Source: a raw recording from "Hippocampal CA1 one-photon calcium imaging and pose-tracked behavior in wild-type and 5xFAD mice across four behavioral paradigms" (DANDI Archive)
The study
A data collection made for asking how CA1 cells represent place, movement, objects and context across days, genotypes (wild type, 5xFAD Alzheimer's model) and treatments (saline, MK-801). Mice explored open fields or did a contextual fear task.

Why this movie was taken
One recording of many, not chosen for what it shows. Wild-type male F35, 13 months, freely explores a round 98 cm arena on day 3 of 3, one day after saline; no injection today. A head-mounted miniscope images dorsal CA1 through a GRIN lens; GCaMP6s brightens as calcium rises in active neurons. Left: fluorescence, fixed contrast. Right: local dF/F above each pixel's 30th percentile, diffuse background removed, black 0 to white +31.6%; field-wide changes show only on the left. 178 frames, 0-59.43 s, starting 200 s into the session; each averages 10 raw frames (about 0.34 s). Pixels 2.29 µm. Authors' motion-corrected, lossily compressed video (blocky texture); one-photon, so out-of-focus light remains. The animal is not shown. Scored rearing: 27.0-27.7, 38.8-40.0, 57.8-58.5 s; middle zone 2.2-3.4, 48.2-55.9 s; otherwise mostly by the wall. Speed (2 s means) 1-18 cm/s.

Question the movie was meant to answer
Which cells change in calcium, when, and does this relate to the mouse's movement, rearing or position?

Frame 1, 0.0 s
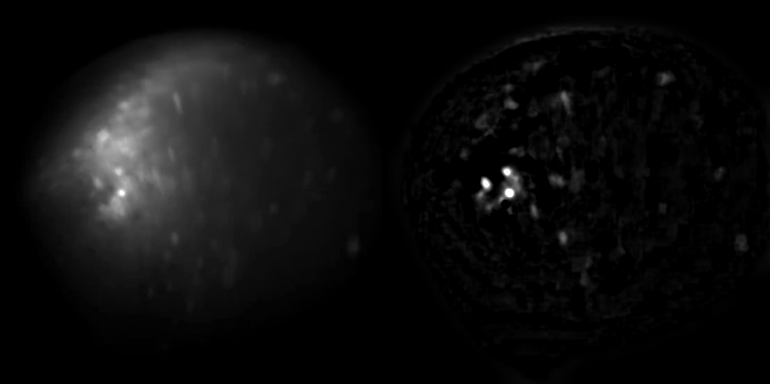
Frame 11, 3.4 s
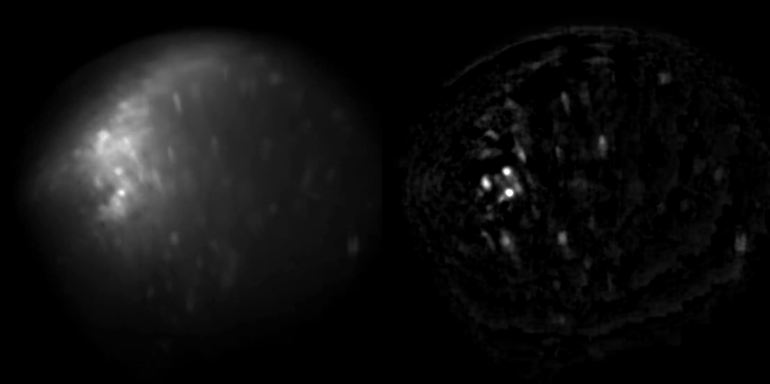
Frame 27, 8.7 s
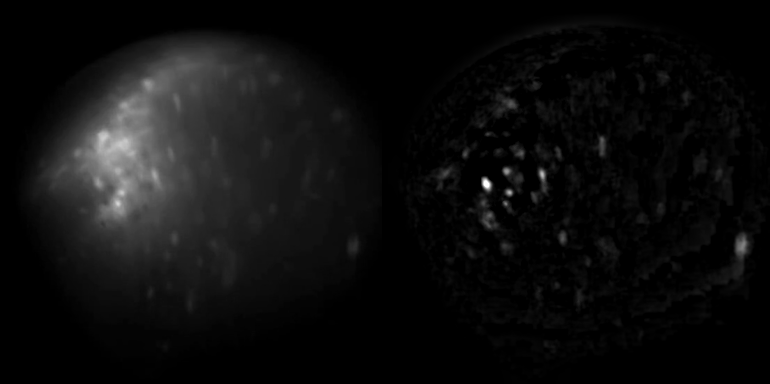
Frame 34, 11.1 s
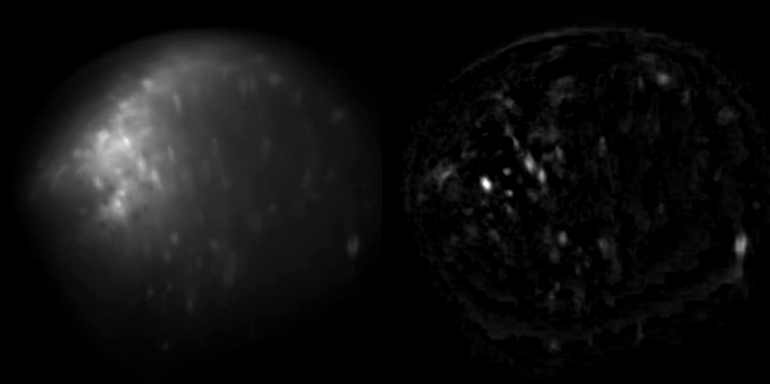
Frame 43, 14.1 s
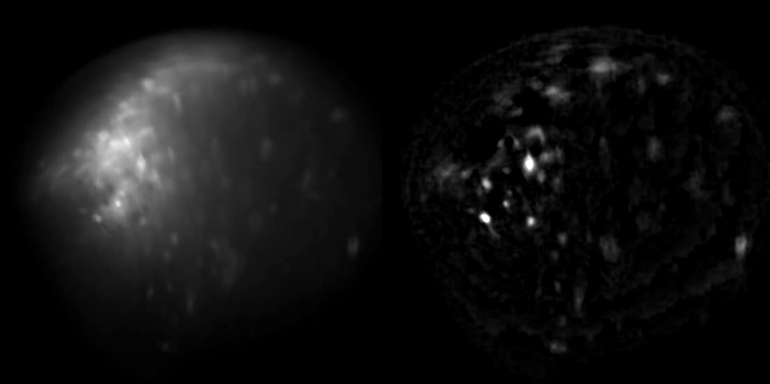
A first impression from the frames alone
A diffuse field-wide signal follows running speed with about a 1 s lag. Earlier notes measured rises of about 12-16% with the sprints near 3, 10, 29 and 47 s, a minimum near 36.9 s when the mouse is almost still, and a correlation of 0.82 with speed. Single cells turn over with their own timing on top of it. From other work, locomotion raises CA1 pyramidal and parvalbumin-interneuron activity, and neuropil carries afferent calcium. Inference: this is a pooled locomotion-state signal. Axial brain motion or blood volume could mimic it, although extra blood should darken the image. Its size matters, because it can contaminate cell traces in any one-photon analysis of speed tuning.

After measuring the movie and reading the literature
Hippocampal background glow follows recent running
In six of six one-minute recordings, from five mice, the blurred background glow of the hippocampus followed recent running and faded over seconds, which pooled out-of-focus nerve-cell calcium probably explains, but the recordings lack the control channel needed to rule out an optical change.

When these mice ran, the blurred light between visible CA1 cells brightened; when they stopped, it faded over seconds. The test that would establish the cause, a calcium-insensitive channel, does not exist here, so cause is inferred.

The pattern itself is sound. Dim-field brightness followed smoothed speed in 6 of 6 clips from five mice, and the correct match of clips to speed traces beat all other 719 pairings. Brightness rose at 12 of 14 run onsets and was lower 2-4 s after 14 of 15 run ends, usually still falling after the first second (12 of 15). In the main clip the correlation is 0.72 without lag and 0.81 half a second later, against at most 0.25 for shifted speed.

The first reader's account needs narrowing. The quoted 0.82 belongs to the dim half; the bright flank follows weakly. Sprint rises are 10-25% for the frame, 16-39% for dim patches and 2-14% for the brightest, inflated by clipped black level. The lag is smoothing over seconds, because speed comes in 2-s bins. Nor is it purely speed: brightness also rises in slow mice in 4 of 6 clips, often near rearing, and F37's hump starts before its fastest bin. 'Active movement' may be the better term, though rearing was noticed after the fact.

Pooled out-of-focus calcium is the likeliest source, about 65%. The slow fade suits GCaMP6s; two main sprints lift dim patches by 26-30% and the brightest by only 2-3%; and the relation survives removal of a crude visible-activity index in 6 of 6.

An optical gain change, about 20%, is the main rival. One gain with one black level explains 82% of dim-patch variance in the main clip, almost all that any single component can explain (84%), and 94 of 95% in F38; it fails in F37 (53 of 68%). Landmark contrast rises with brightness, and the dark margin follows, which literally meets the reader's refutation condition but is also expected of scattered light. Focus covaries in F38 and residual displacement weakly in two clips. The video was already motion-corrected, so original movement is unseen. Averaging ten frames cannot create the pattern.

The record reports selectivity of extracted cells only. Mobility-sensitive CA1 cells in one-photon recordings are known (PMC9744181), as are speed-tuned CA1 interneurons (PMC10808551). I found no paper plotting this background against speed, but it is expected from those. The practical message, for these six clips, is to test speed tuning of cells after regressing out background.

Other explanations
1) Optical gain or collection change (axial seating, coax load, LED), about 20%, raised after a check. For: single-gain fit close to the first component in dim patches of 5 of 6 clips (0.82/0.84, 0.78/0.83, 0.77/0.82, 0.70/0.74, 0.94/0.95); stable-landmark contrast slope 0.32-0.97 (bright) and 0.53-1.5 (dark), where 1 is pure gain; F38 events nearly affine (R2 0.80-0.91); rearing would load the head too. A tissue-wide calcium rise seen through vessels gives a similar pattern, so this does not separate them. Against: F37 fits badly (0.53/0.68; all patches 0.41/0.58); affine R2 0.00-0.72 in main sprints; continued fall for seconds after running; no consistent focus or residual-displacement relation. Exceptions: r(F, focus) -0.54 F38, -0.37 F28; r(F, displacement) -0.35 F35 day 2, -0.30 F37. 2) Blood volume or absorption, about 6%: seconds-long lag fits; more blood should darken green light (established knowledge); no reflectance channel. 3) Light leak or position, about 3%: F38 stays by the wall throughout yet modulates; positions were not available. 4) Only spill-over from visible cells, about 6%: F28 r 0.92, F14 0.66, main 0.48 for; F35 day 2 -0.04, F37 0.27, F38 0.35 against. 5) Chance: rejected by shifted and mismatched nulls.

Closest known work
Nearest: PMC9744181 (opened, passages): one-photon CA1 pyramidal cells in mice exploring an open field are mostly mobility-sensitive, more often to high mobility. Same region, method and behaviour; it used background-subtracted single cells. What is left as new is only the diffuse background's graded, seconds-long relation to speed, in six clips. PMC6338468 (opened, passages): one-photon GRIN-lens GCaMP6s with field-synchronous neuropil argued to be a mean-field readout; same kind of signal, but striatal cholinergic cells, and no speed relation in passages read. PMC10808551 (opened, passages): 63.7% of CA1 PV and 56.6% of SOM interneurons correlate positively with running speed; a possible source, but two-photon, virtual-reality and cell-type specific. PMC12219470 (opened, passages): dual-channel CA1 miniscope with dTomato, hardware for the missing control; no background-speed result in passages read. PMC8775446 (opened, passages): CA1 one-photon, extracted cells; no background-speed result in passages read. PMC12509495 (abstract only): cholinergic modulation of the hippocampus correlates with movement speed.

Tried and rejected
Could processing make it? Averaging 10 raw frames (0.34 s) and fixed contrast cannot create a seconds-long speed relation. Clipping at zero inflates percentages. Two-second speed averages blur the lag. Authors' motion correction hides original displacement, so my small residuals (main median 0.07 px) do not show that the brain or scope was still. The excerpts are about 60 s of 12 min, so session-wide stability is untested. The right panel removes field-wide change and was not used. Saturation and chance alignment rejected. Landmark contrast did not separate tissue light from gain. Single-gain test came out largely for gain in dim patches and against it in F37. Lag maps were mostly zero; no travelling wave claimed. Weak F14 slope (0.77% per cm/s against 1.7-7.5%) is one animal with a different black level, not read as genotype.

